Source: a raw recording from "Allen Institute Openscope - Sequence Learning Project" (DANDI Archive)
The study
Head-fixed mice on a running wheel passively watch three 2 s natural movie clips (A, B, C) while two-photon microscopy images four visual cortical areas, to ask whether neurons come to predict a learned sequence.

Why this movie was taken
One of many recordings, not chosen for its content; a random-order session with no earlier A-B-C training on record. Awake female mouse 703102, 129 days old, Cux2-CreERT2;Camk2a-tTA;Ai93 (GCaMP6f in upper-layer excitatory neurons, brighter when a cell fires). Anteromedial visual cortex (AM), 181 µm deep, 35 min into the session. Left: fluorescence. Right: dF/F against each pixel's median in this clip, 0 to +68%; flickering speckle is noise. Four raw frames averaged per frame, about 0.42 s apart, 0-59.32 s; 1.2 µm pixels; motion-corrected, smoothed; single plane. Onsets (s): C -1.2, grey 0.8, B 2.8, A 4.8, A 6.8, grey 8.8, A 10.8, B 12.8, grey 14.8, A 16.8, grey 18.8, A 20.8, A 22.8, B 24.8, B 26.8, A 28.8, A 30.8, A 32.8, B 34.8, grey 36.8, A 38.8, grey 40.8, C 42.9, B 44.9, A 46.9, A 48.9, C 50.9, grey 52.9, C 54.9, B 56.9, grey 58.9. Running: 8-42 cm/s (3 s means).

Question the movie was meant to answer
Which cells, if any, change fluorescence, when, and is this related to the clips, grey screen or running?

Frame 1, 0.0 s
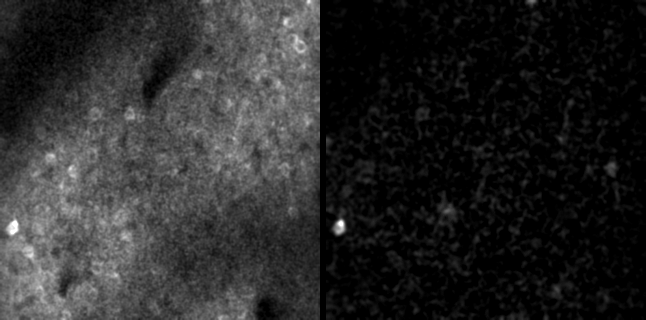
The tissue is upper-layer cortex of AM, a higher visual area, where excitatory neurons combine visual input with signals related to movement and behavioural state. Spikes open voltage-gated calcium channels, calcium binds GCaMP6f, and the soma brightens within a fraction of a second, then dims over roughly a second as calcium is cleared. The pale rings are somata with indicator in the cytoplasm but little in the nucleus. The haze between them is unresolved dendrites and axons, and the dark elongated gaps and broad dark band are probably blood vessels and the shadow of a surface vessel. With the clips in random order, the experiment can test for responses to clips, grey or running, while sequence prediction should have little to work with.

Now, about 1.2 s into clip C, activity is sparse. One soma at the field's edge is far above its own median and very bright in raw fluorescence, so it has probably just fired a burst, though the onset precedes the movie. A second neuron in mid-field shows a weak rise with a faint branched outline, perhaps its proximal dendrites, and a few other somata are barely above noise. Most labelled cells sit near baseline. One frame cannot tie the active cell to clip C or to running.

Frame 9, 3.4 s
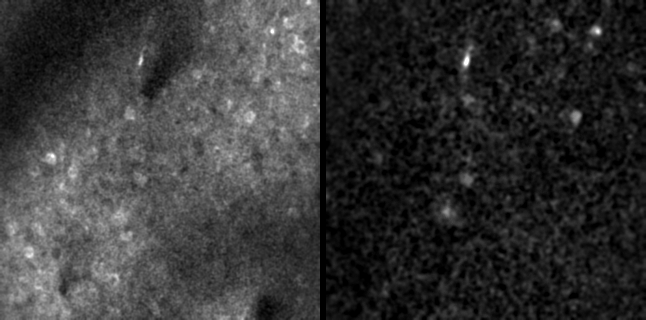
Activity passes between small, mostly different sets of neurons, with no sign of the whole population switching on together. The edge soma is active to 0.4 s but near baseline by 0.8 s, consistent with calcium clearance after a burst. At 0.8 s, as clip C gives way to grey, a lower neuron fires the strongest burst so far: its soma passes the 68% display ceiling and several dendrites light up with it, probably through back-propagating spikes. By 1.3 s the dendrites have faded while the soma stays bright, and by 1.7 s it is much dimmer. A neuron on the opposite side peaks at 1.3 s, 0.5 s into grey, and fades more slowly. This could be late-C drive, an offset response or spontaneous firing; one transition cannot say.

The weak mid-field focus becomes several separate spots at 2.1-2.5 s, then a diffuse patch still visible at 3.4 s. It is probably dendrites or an out-of-focus cell, and because it precedes clip B, B did not start it.

A thin process beside the vessel, probably a dendrite, is already active at 2.5 s, still in grey. Another soma switches on at 2.9-3.4 s. Each frame averages about 0.42 s, so early-B drive is possible. The faint widespread rise at 3.4 s is as large over the vessel shadow as over tissue, so light from the screen is likelier than neuropil activity.

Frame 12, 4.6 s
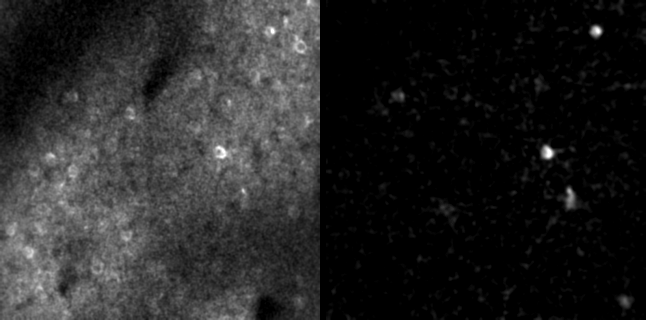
Clip B is accompanied by a relay of brief bursts in individual neurons rather than a shared response. The soma near the upper edge, only modestly raised at 3.4 s, is intensely bright at 3.8 and 4.2 s and lower by 4.6 s. It probably fired a burst of spikes about 0.6-1 s into B, then calcium clearance began to win. That timing would suit a response to a particular moment in the clip, but only B's later repeats can test this.

Meanwhile the process beside the vessel and the soma active earlier fade to near baseline by 4.2 s, when a neuron beyond the vessel briefly rises. At 4.6 s a ring-shaped mid-field soma switches on sharply, with a smaller elongated body, perhaps a cell with its dendrite, below it. Clip A starts at 4.8 s, so these are more likely late-B or spontaneous events.

The widespread haze has now dropped, over the vessel shadow as much as over tissue. That fits a darker passage of the clip putting less light into the microscope rather than quieter neuropil; nothing here separates running from B.

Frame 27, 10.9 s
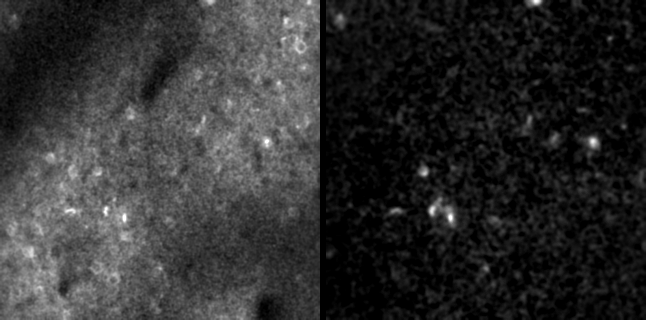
The neurons keep firing in brief, sparse bursts, and the repeats of clip A and grey now show that some of these bursts recur. About 1.1 s into the first A, two separate somata are intensely active. The lower one is silent at 0.8 s into the second A but bursts again at 8.0 s, 1.2 s after onset, so a late-A response is already a good candidate. A soma-and-process patch beside the small lower vessel follows it at the end of both As (6.7 and 8.4-8.8 s), and another mid-field soma fires at 6.3 s in the first A only.

Grey repeats too. The neuron active 0.5 s into the first grey fires again at 9.3 s, 0.5 s into this one, and the same group of spots, probably dendrites, lights up from 10.5 s, about 1.7 s into grey as before.

At 10.1 s an edge neuron lights up together with several long dendrites, probably because spikes back-propagate and open dendritic calcium channels. The dendrites are almost dark by 10.5 s while the soma is still bright at 10.9 s, as expected if thin branches clear calcium faster.

At 10.9 s the grey spots persist, and a soma that fired 0.2-0.4 s into both earlier As fires again. Its repeated timing suggests an early-A response, possible because one frame averages about 0.42 s. The broader noise is present over the vessel shadow and is probably screen light.

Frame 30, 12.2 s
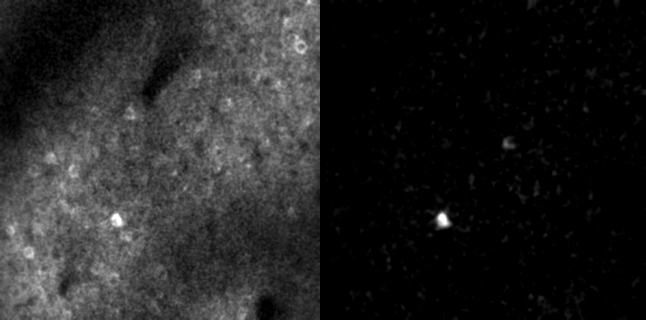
Clip A again recruits its late neuron. The lower soma rises modestly at 11.8 s, about 1 s into A, and is intensely bright by 12.2 s, having probably added spikes faster than calcium could be cleared. It is the same cell that burst 1.1 s into the first A and 1.2 s into the second, so it has now fired in all three and a response to a late feature of the clip is the likeliest reading, though running is unchecked. Faint signal beside it at 11.4 and 11.8 s may be its own dendrites or another cell's processes.

A different neuron, in mid-field, lights up with thin processes at 11.4 s, 0.6 s into A; it was faintly raised at 0.7-0.8 s into the two earlier As. The processes largely disappear by 11.8 s while its soma is still raised, and the soma nears baseline by 12.2 s, again consistent with faster clearance in dendrites.

Most of the compact spots and short segments of 10.9 s are weak or gone by 11.4 s. Their main group began during grey, so this looks like the decay of a real dendritic signal. The broad noise falls with it, but equally over the vessel shadow, as screen light would.

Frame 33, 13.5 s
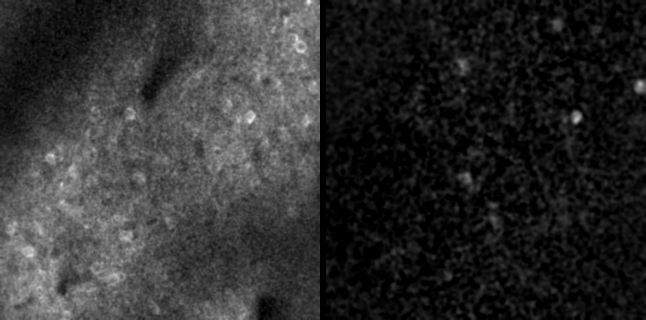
Firing passes to new cells across the A-to-B transition, and two of them repeat earlier timing. The intensely bright lower soma falls almost to baseline within one step, by 12.6 s. That is quick even for GCaMP6f, so its burst was probably short.

At 12.6 s, 1.8 s into A, a process and adjoining patch light up beside the small lower vessel, then are nearly gone by 13.0 s. This is the same patch that was active at the end of the first two As, so an end-of-A response now has three occurrences.

A neuron beyond mid-field jumps to intense activity at 13.0 s, about 0.2 s into B, and is already dimming by 13.5 s. It is the soma that switched on just after the first B began, when grey rather than A came before. Firing at both onsets makes an early-B response more likely than late-A or spontaneous firing; each frame averages about 0.42 s, which leaves room for visual delay. By 13.5 s an edge neuron has switched on and a mid-field soma has risen modestly. The faint field-wide rise, as at 3.4 s, also covers the vessel shadow and is probably light from B's opening frames.

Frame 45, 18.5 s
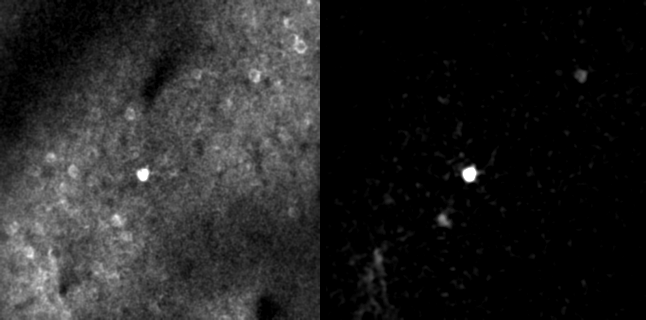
Late in clip A, AM again turns on a small chain of neurons, and several clip responses now look reproducible. The lower late-A soma bursts at 18.1 s, 1.3 s into A, its fourth A in a row. A mid-field soma, quiet at 17.7 s, is raised with it and intensely bright with faint proximal processes at 18.5 s; it is the cell that burst 1.5 s into the first A. At 18.5 s, 1.7 s into A, branched processes brighten beside the small lower vessel, as near the end of every A so far.

The upper-edge soma fires strongly from 13.9 to 14.7 s, about 1-1.9 s into B. It is the same cell as at 3.8-4.2 s, so it prefers mid-to-late B. The mid-field ring soma of 4.6 s also returns, weakly, at 14.7 s, again at B's end.

During grey, the same two compact spots and segment seen in both earlier greys brighten together by 16.0 s, persist at 16.8 s and are gone by 17.7 s. They are probably dendrites of an out-of-plane neuron driven by grey. The faint field-wide rise at A's onset also covers the vessel shadow, so it reports screen light, while a corner soma active at 17.2 s also fired at two earlier A onsets.

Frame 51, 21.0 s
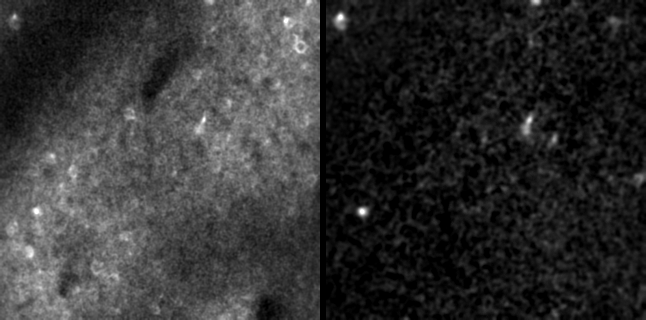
AM becomes quieter as clip A gives way to grey, and its late-A activity ends quickly. The bursting mid-field soma is far dimmer by 18.9 s and at baseline by 19.4 s, so calcium was cleared without renewed firing. The processes beside the small lower vessel have nearly faded too. A separate lower soma is strongest at 18.9 s but had already flickered at 17.7-18.1 s, so grey did not start it.

About 1 s into grey, an upper-edge neuron lights up with several long dendrites. By 20.2 s the dendrites have mostly faded while its soma is brighter, then the soma dims, again suggesting back-propagating spikes and faster dendritic clearance. It is the same neuron as at 10.1 s, 1.3 s into the other grey that followed A. It was only weakly raised in the grey after C and silent in the grey after B, so A's offset may matter as well as grey. The paired spots of the earlier greys do not appear this time.

At 21.0 s, 0.2 s into A, scattered somata and short segments appear. The corner soma and short segments near mid-field were also active at earlier A onsets, and the resting cells keep their positions and outlines, so these are probably early-A responses. The broader noise rises over the vessel shadow too, as screen light would.

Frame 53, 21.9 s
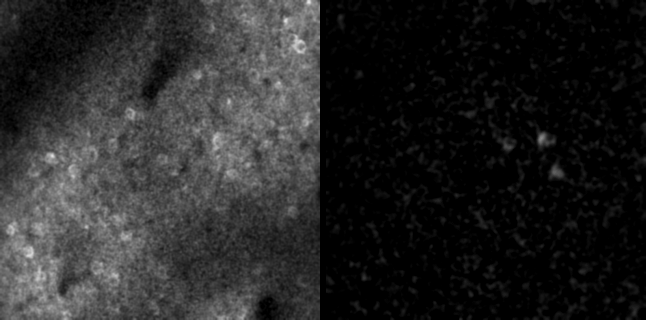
Early in clip A, AM gives a modest response confined to a few cells. Two neighbouring mid-field somata are raised by 21.5 s, 0.7 s after A's onset, and remain so, slightly weaker, at 21.9 s, while a third soma beside them stays faint. The lower of the pair shows a short process at 21.5 s that is gone by 21.9 s, as expected if it fired a few spikes and its thin dendrite cleared calcium first. The delay is long enough for a visual response. The lower member is the neuron that lit up with processes 0.6 s into an earlier A, and one or both have been at least faintly raised 0.4-0.8 s into each A so far, so a weak early-A response is now a good candidate.

The bright spots and segments of 21.0 s are weak or gone by 21.5 s. The resting somata and the small lower vessel have not moved in between, so this is probably decay of real, brief calcium signals rather than a change of plane. The broader noise fell with them, over the vessel shadow as well, which fits dimmer screen light. Running cannot be separated from A here.

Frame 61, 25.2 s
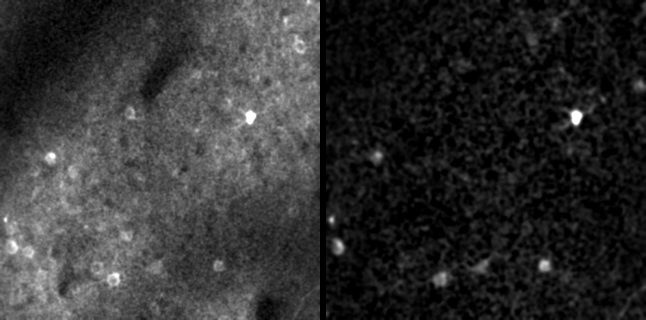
AM's firing moves through a quiet spell and individual bursts in A to a small group early in B. At 22.3 s the mid-field pair is almost at baseline, and the late-A neuron, active in every earlier A, has stayed silent throughout this one; only the patch beside the small lower vessel fires, at 22.7 s. The pair's upper member rises again by 23.1 s, 0.3 s into the second A, supporting a weak early-A response; a stronger soma nearby is dimming by 23.6 s.

By 24.0 s, 1.2 s into A, the late-A neuron is back, intensely bright with short radiating dendrites, then largely cleared by 24.8 s. It therefore skips some presentations rather than simply weakening with repetition. At 24.8 s, as A ends, the soma beside the small lower vessel lights up, at the same place as the late-A patch and processes.

At 25.2 s, 0.4 s into B, the neuron that fired just after the first two B onsets bursts with visible processes, a third early-B response. Several other somata rise with it, including the lower cell that burst as clip C ended. The faint background rise is equally strong over the vessel shadow and is probably screen light, so it adds nothing to the case for B.

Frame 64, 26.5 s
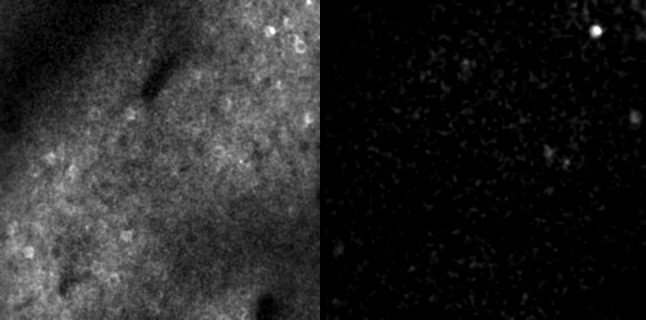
AM moves from its early-B burst to a later, smaller set of active neurons. The strongest clip response is the upper-edge soma: it switches on by 25.7 s, 0.9 s into B, peaks at 26.1 s and is clearing by 26.5 s. It is the same cell that was active about 1-1.4 s into the first B and at 1.1-1.9 s into the second, so it has now fired mid-to-late in three Bs of three. The upper-edge neurons that fired in grey are different cells, so they do not weaken that selectivity. B's repeat at 26.8 s is a direct test.

The intense soma of 25.2 s is almost cleared by 25.7 s, when its immediate neighbour is weakly raised. An edge neuron bursts by 25.7 s with a faint dendrite that is gone by 26.1 s, while its soma stays bright.

Most of the lower somata of 25.2 s are dim by 25.7 s, and one fades over three steps, as calcium clearance would give. The background drops by 26.5 s, as at 4.6 s, also late in B. It drops just as far over the vessel shadow, so a darker passage of the clip is likelier than quieter neuropil.

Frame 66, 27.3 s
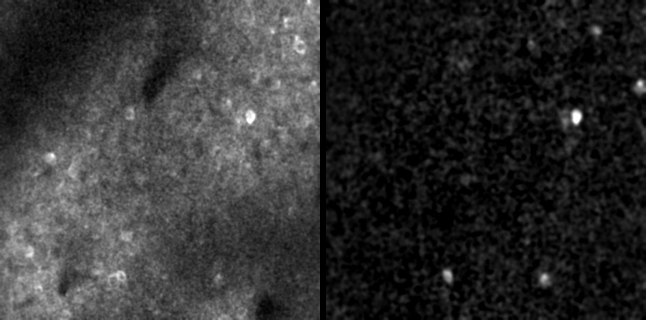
AM's early-B neuron answers again as clip B repeats. Its soma, quiet at 26.5 s, is raised at 26.9 s with faint thin processes, then intensely bright at 27.3 s after the processes have faded. Spikes probably invaded its dendrites, which cleared calcium while the soma accumulated more. It is the same cell that fired at the three earlier B onsets, and here B itself came before, so an early-B response is likelier than leftover late-B or spontaneous firing. The first frame begins about 0.1 s into B but averages some 0.42 s, which allows for visual delay.

The mid-field ring soma seen at the end of the first two Bs is also raised at 26.9 s, just as the previous B ends. The upper-edge soma has fallen almost to baseline by then, so its burst is over; its weak return at 27.3 s is earlier than its usual B timing.

At 27.3 s two lower somata and an edge soma appear. The edge soma also fired early in the two preceding Bs, so it may join this early-B group. The pattern of resting somata begins to change slightly here, so a small axial shift may have helped the lower cells into view. The broader noise covers the vessel shadow and is probably screen light.

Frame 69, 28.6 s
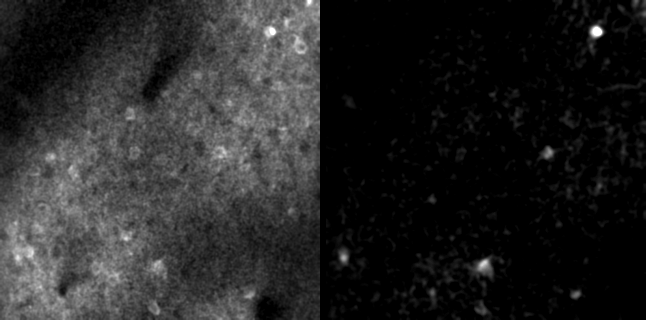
AM again turns on its best clip-B neuron in the direct repeat. The upper-edge soma stays weak at 27.3 and 27.8 s, then is intensely bright at 28.2 and 28.6 s, 1.4-1.8 s into B. The same cell has now fired mid-to-late in all four Bs, too often to dismiss easily as chance. Its timing varies by roughly half a second, so it may not follow one fixed visual feature, and running is unchecked.

The strongly active soma of 27.3 s clears within one step; the weaker signal at 27.8 and 28.2 s belongs to its neighbour. One cell of the lower ring pair brightens further at 27.8 s while its partner does not, so it probably fired rather than simply entering focus.

By 28.6 s a lower soma with short processes and a mid-field ring soma have switched on. The ring soma is the one active at the end of all three earlier Bs, so B now seems to pass through early, middle and end neurons. The background drops late in B once more, over the vessel shadow too, so screen light explains it. The resting pattern still differs slightly from the rest of the movie so far, so a small plane shift probably continues.

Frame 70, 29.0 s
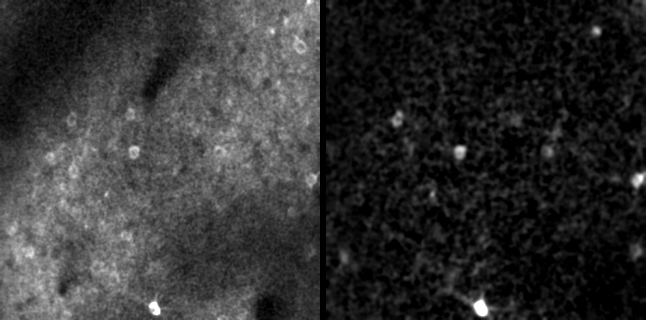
AM hands its activity to new neurons just as B gives way to A. The upper-edge soma drops to a weak residue by 29.0 s, so its latest burst ended around B's offset and calcium clearance now dominates. That keeps the mid-to-late-B reading intact.

A lower-edge soma, only a modest ring at 28.6 s, is now the brightest cell in the field, with a thin process running from it. It was already in the plane, and its own fluorescence rises steeply, so it almost certainly fired a burst that also raised dendritic calcium. A mid-field ring soma and a side-edge soma switch on too. At 0.2 s into A the frame spans both late B and the first moments of A, so neither can be excluded; the side-edge soma was faintly raised at some earlier A onsets.

Broader noise returns, as at 10.9 and 21.0 s, both just after an A onset. It is as strong over the vessel shadow as over tissue, so A's bright opening is the likely source. Separately, the resting somata match their usual pattern less well here than at any earlier moment, so a small axial shift probably does help some of these cells appear.

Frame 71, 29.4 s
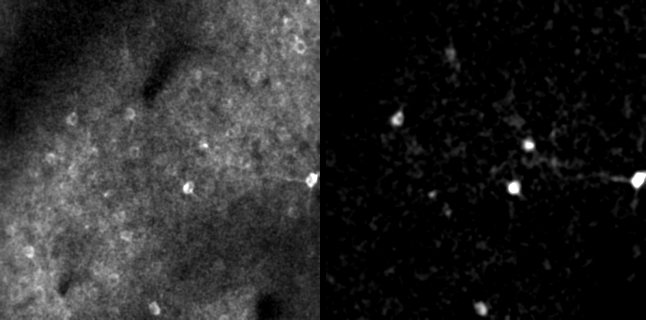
AM adds a new pair of neurons early in A. Two mid-field somata, both near baseline at 29.0 s, are intensely bright 0.6 s into A, and the lower one has a short process. They are not the pair raised 0.7 s into an earlier A: the upper lies some 20 µm from its counterpart and the lower some 50 µm. Neither was strongly active in any of the six earlier As. A response to A alone does not explain why they stayed silent before; preceding B, running or a slightly different plane could matter. The direct repeat of A at 30.8 s can test this.

The edge neuron, already active at 29.0 s, brightens further as a long dendrite lights up toward mid-field. Added spikes probably carried calcium into the branch, but whether this A started them is uncertain. Meanwhile the lower-edge soma dims to about half and the mid-field ring soma of 29.0 s returns almost to baseline, so their bursts have ended.

The broader noise has subsided, over the vessel shadow too, as the screen darkens. The plane has probably not fully returned, but a small shift is unlikely to explain such bright somata. Running remains unchecked.

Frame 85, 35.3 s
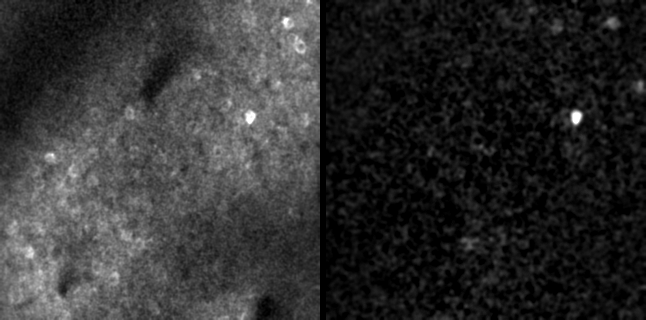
AM now gives its best evidence for a late-A response. The lower late-A neuron bursts in each of three consecutive As: at 29.9 s with radiating dendrites, at 32.0 s and at 34.1 s, always 1.1-1.3 s after onset and near silent between. Each burst is shorter, bright for three, two and then one frame. Adaptation could do this, though the first two As, also back to back, gave equal responses. A mid-field soma follows it for two As, weak then strong, but is absent late in the third, and the soma beside the small lower vessel fires at the end of all three, 30.7, 32.8 and 34.5 s.

The new pair of 29.4 s also returns, more weakly and later. Its lower member is bright at 32.0 s, 1.2 s into the second A, and modest at 34.1 s, while the upper is only faintly raised. Both were quiet in earlier As, so something about this run of As, or the animal's state, matters.

At 34.9-35.3 s the early-B neuron fires again, its fifth B in five. The faint rise everywhere, including over the vessel shadow, is probably screen light. Running remains unresolved.

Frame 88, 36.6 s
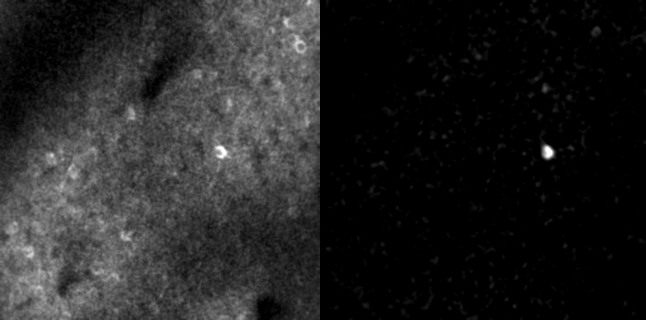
AM passes through an early, a middle and an end neuron in this clip B, all matching earlier Bs. The soma that was intense 0.5 s into B is almost cleared by 1.0 s, leaving it and an adjacent soma weakly raised. The same handoff between these neighbours followed its bursts at 25.2 and 27.3 s. The soma has fired at all five B onsets, after grey, A or B, so it is an early-B neuron whatever came before.

The upper-edge mid-to-late-B soma rises only modestly at 36.2 s and fades, much weaker than in the four earlier Bs. Spiking varies from trial to trial even when its place in the clip is kept.

By 36.6 s, 1.8 s into B, the mid-field ring soma has burst, quiet one step before. It is the same cell that was active at the end of all four earlier Bs, here at its strongest so far. Together the three cells mark out successive parts of the clip, as sparse, well-timed episodes do in V1 during natural movies (PMC8397750).

The field-wide signal drops at 1.7-1.8 s into B once more, over the vessel shadow by the same amount. That recurrence points to screen light rather than neuropil or clip-locked movement.

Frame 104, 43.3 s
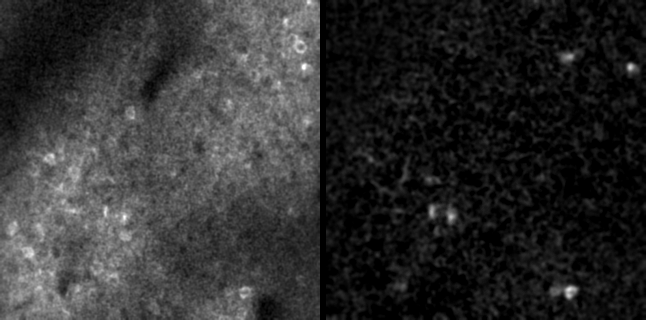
AM alternates between near silence and isolated bursts, and grey now recruits neurons as reliably as a clip. At 37.0-37.9 s a mid-field neuron bursts with long branching dendrites just as grey replaces B; it fired weakly at the same point of the other grey that followed B, and not in greys after A. The upper-edge neuron that fired about 0.5 s into two earlier greys is active at 37.0-37.4 s and again at 41.2 s, 0.4 s into grey, so it looks driven by grey onset, though it missed two greys. From 42.1 s, 1.3 s into grey, the familiar paired spots return, present in four greys of six. The long-dendrite neuron, strong in the first two greys after A, is only weakly raised at 42.9 s.

Clip A again recruits its late-A neuron. The lower soma, quiet just before A, is bright 1.2 s into it and at baseline 0.4 s into grey. Grey before A does not guarantee the response, since it was silent in an earlier A that also followed grey. A mid-field soma rises weakly beside this event.

By 43.3 s, edge, upper and lower ring somata are visible with a field-wide rise 0.4 s into C. The rise is as large over the vessel shadow, so it is probably screen light.

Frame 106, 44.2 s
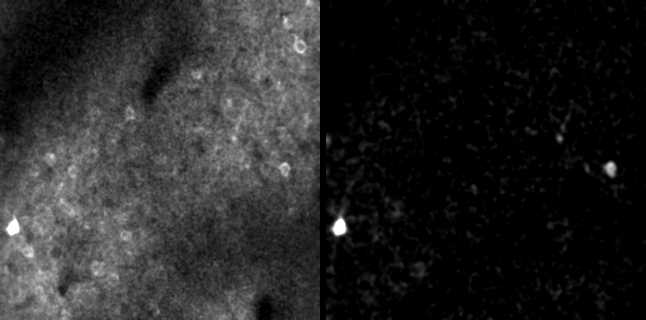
AM recruits two neurons in turn during clip C, and the second repeats its timing from the first C. A side-edge soma is intensely bright with short proximal processes 0.9 s into C, then clearly dimmer by 44.2 s as calcium clearance overtakes spiking. It was faintly raised at 1.2 s into the first C, as its fading signal would be. By 44.2 s a soma at the opposite edge, a resting ring in the plane one step earlier, has become the brightest cell in the field, with a faint dendrite. Focus alone cannot explain so steep a rise, so it almost certainly burst. It is the same edge soma that was bright 1.2-1.6 s into the movie's first C, and it has stayed almost silent through the Bs, As and greys between. Two events are suggestive; C at 50.9 and 54.9 s can test it, and running is unchecked.

The somata and paired spots of 43.3 s are gone within one step. The spots began in grey and were already fading, so calcium decay explains them as well as any change of plane. The field-wide signal drops only by 44.2 s, over the vessel shadow too, following the clip's own light.

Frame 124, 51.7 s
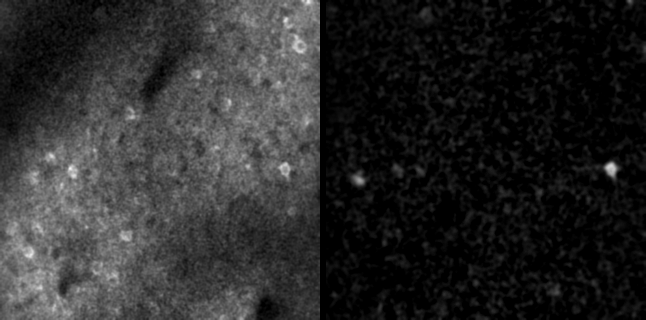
AM runs through its established sets of neurons in C, B and A. As C ends, at 45.0 s, the lower neuron with radiating dendrites that burst at the end of the first C bursts again. The early-B neuron fires at the same moment, the upper-edge one weakly at 46.3 s, and the mid-field ring soma strongly at 46.7 s, 1.8 s into B, as at the end of every B so far. The early-B neuron has now followed grey, A, B and C alike, so it responds to B rather than to one particular transition.

The late-A neuron bursts with radiating dendrites 1.1 s into A but gives only a trace late in the next A. Adaptation would fit, but in an earlier back-to-back pair it was silent first and strong second, so trial-to-trial variability fits better. The mid-field late-A soma is intense instead at 50.5 s.

C's return gives a strong C candidate. The side-edge soma seen 0.9 s into the last C is quiet between, then bright again 0.8 s into this one. The opposite-edge neuron's 1.2-1.3 s timing has not been reached.

The field-wide signal follows the same course in each clip and is equal over the vessel shadow, which identifies it as screen light. Running remains untested cell by cell.

